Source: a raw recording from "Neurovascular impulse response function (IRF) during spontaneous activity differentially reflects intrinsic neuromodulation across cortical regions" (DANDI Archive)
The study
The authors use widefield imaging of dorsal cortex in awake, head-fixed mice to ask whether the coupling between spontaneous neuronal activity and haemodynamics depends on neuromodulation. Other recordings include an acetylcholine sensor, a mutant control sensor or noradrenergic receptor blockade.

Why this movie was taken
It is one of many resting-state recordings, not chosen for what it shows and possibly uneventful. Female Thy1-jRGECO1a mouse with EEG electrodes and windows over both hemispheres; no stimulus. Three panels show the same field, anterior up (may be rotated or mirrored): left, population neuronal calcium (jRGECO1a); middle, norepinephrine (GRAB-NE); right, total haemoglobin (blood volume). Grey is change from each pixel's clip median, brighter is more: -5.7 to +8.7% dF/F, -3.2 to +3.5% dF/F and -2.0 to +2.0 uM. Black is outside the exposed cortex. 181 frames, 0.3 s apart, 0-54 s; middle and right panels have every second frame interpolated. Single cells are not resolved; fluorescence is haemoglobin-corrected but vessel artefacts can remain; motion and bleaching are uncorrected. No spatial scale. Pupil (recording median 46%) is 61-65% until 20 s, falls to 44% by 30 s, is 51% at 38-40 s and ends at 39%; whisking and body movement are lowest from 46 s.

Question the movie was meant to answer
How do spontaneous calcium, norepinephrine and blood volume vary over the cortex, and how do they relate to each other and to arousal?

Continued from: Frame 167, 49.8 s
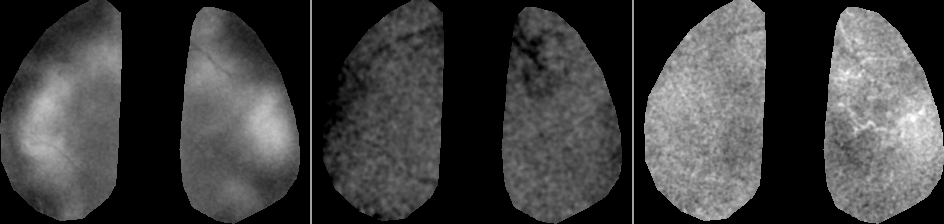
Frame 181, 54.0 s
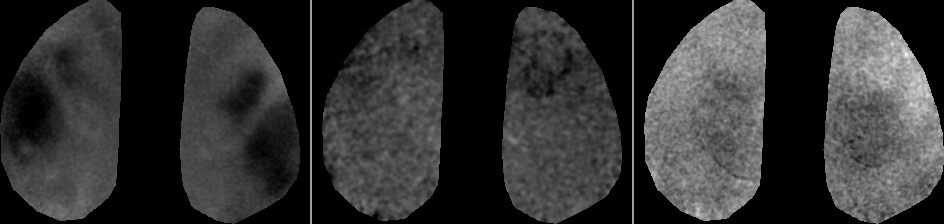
Lateral neurons on both sides end their activity in a deep quiet phase, while vessels still hold blood over the same territory. Lateral calcium peaks in one hemisphere at 50.4 s and then in both at 50.7 s, about equally strongly, eases by 51.3 s, and returns in one hemisphere at 51.6 s and both at 51.9 s. Apart from a brief marginal burst on both sides at 53.1 s, it then fades to near-mirror low islands by 53.4-54.0 s, probably through synchronised inhibition or lost thalamic drive.

Central branches fill strongly at 50.4 s and fade as lateral filling peaks, near 51.0 s in one hemisphere and 51.6 s in the other, within about 1 s of the bilateral burst. The response is about a third larger in the hemisphere that fired again at 51.6 s. Blood volume has swung more on that side during cortex-wide changes as well, so vessel density or optical sensitivity may explain the difference rather than stronger coupling. Central blood volume is now low on both sides; any emptying over the quiet islands has yet to follow fully.

GRAB-NE stays 0.9-1.8% below its median through this filling and emptying, so it no longer mirrors blood volume closely. That fits norepinephrine withdrawal during low arousal, though bleaching or slow drift may add. The anterior rings join a dark trunk, so they are probably vascular artefacts.

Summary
Cortical neurons, vessels and probably noradrenergic axons interact here without a stimulus. Excitatory neurons fired in brief, often bilateral bursts: medial at 2.1-2.4 and 11.4-12.3 s, lateral or anterolateral at 5.4, 13.8, 15.3, 17.1, 21.9, 23.1, 29.4, 32.1, 42.6 and 50.7 s, posterior at 38.1 s. The hemispheres matched best medially (r about 0.95) and less laterally (0.56), as in other mice (PMC6510533). Callosal coupling or shared thalamic input could synchronise them. The second medial burst coincided with the largest body movement; the 42.6 and 50.7 s lateral bursts came when the animal was nearly still.

Bursts were followed within about 0.6-1.5 s by filling of vessels in the same territory, probably through arteriolar dilation, clearest at 3.6, 12.6-13.2, 39.6 and 43.8 s. Broader filling and emptying, often about every 2 s, was superimposed and hid weaker local responses. GRAB-NE usually moved opposite to blood volume in the same sample. As arousal fell, lateral neurons alternated between bursts and deep, near-mirror quiet phases (36.3 s, and repeatedly after 40 s). By 54.0 s they were quiet again, lateral vessels still held blood, central blood volume was low and GRAB-NE was low everywhere.

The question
The movie answers partly. Blood volume behaved as a local signal plus a shared one, as described in visual cortex (PMC4922613). With the cortex-wide mean removed, blood volume in all ten regions followed that region's calcium by 0.6-1.2 s (r 0.47-0.79), as it did in another recording of this mouse. The shared swings (6.6, 33.6 s) were not predicted by mean calcium. GRAB-NE was mostly broad and opposed blood volume at zero delay (r -0.56), with no opposition one sample later, which fits contamination better than adrenergic constriction on this time scale. Its trunks brightened together with those in the calcium panel (r 0.81), so motion or vessel optics contribute. A mutant sensor in another mouse also swung by 0.6% between samples and rose by about 1.4% for several seconds as its pupil dilated, and widefield GRAB-NE signals elsewhere resembled plain GFP (PMC12119086). Averaged over 2 s, calcium and GRAB-NE declined with the pupil (r about 0.66) while blood volume did not (r about 0), but bleaching or drift could add to those declines. The low signal after 48 s fits norepinephrine withdrawal without proving it. One 54 s clip cannot establish whether norepinephrine changes coupling.

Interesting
1. Lateral neurons enter near-mirror quiet phases (36.3, 43.5, 53.4-54.0 s). These could be local down-states in quiet wakefulness, when callosal coupling between barrel cortices is strongest (PMC8253780). The calcium pattern is convincing; the mechanism is a guess. Aligning calcium with EEG and whisking, then silencing the thalamus or callosum, would test it.

2. Mean GRAB-NE rises 0.6-1.8 s after mean calcium (r 0.43 at 1.2 s, slow drift removed), clearest after the first medial burst, when it stayed high although blood volume was up. Locus coeruleus release accompanying movement could explain this; so could motion or slow vascular absorption. I am fairly sure of the timing in this clip and unsure that it is norepinephrine. Recording locus coeruleus axon calcium, with the mutant sensor as control, would test it.

3. Active regions keep or gain blood while surrounding cortex loses it (28.2, 39.6 s). Local dilation could add to, and so override, a broader constricting or pressure-driven signal. I am fairly sure of the pattern, unsure of its cause. Adrenergic blockade, with blood pressure and breathing recorded and faster sampling, would separate these. Blood volume swings about 1.3 times more in one hemisphere even during shared changes and in another recording, so differences between sides need not mean different coupling.

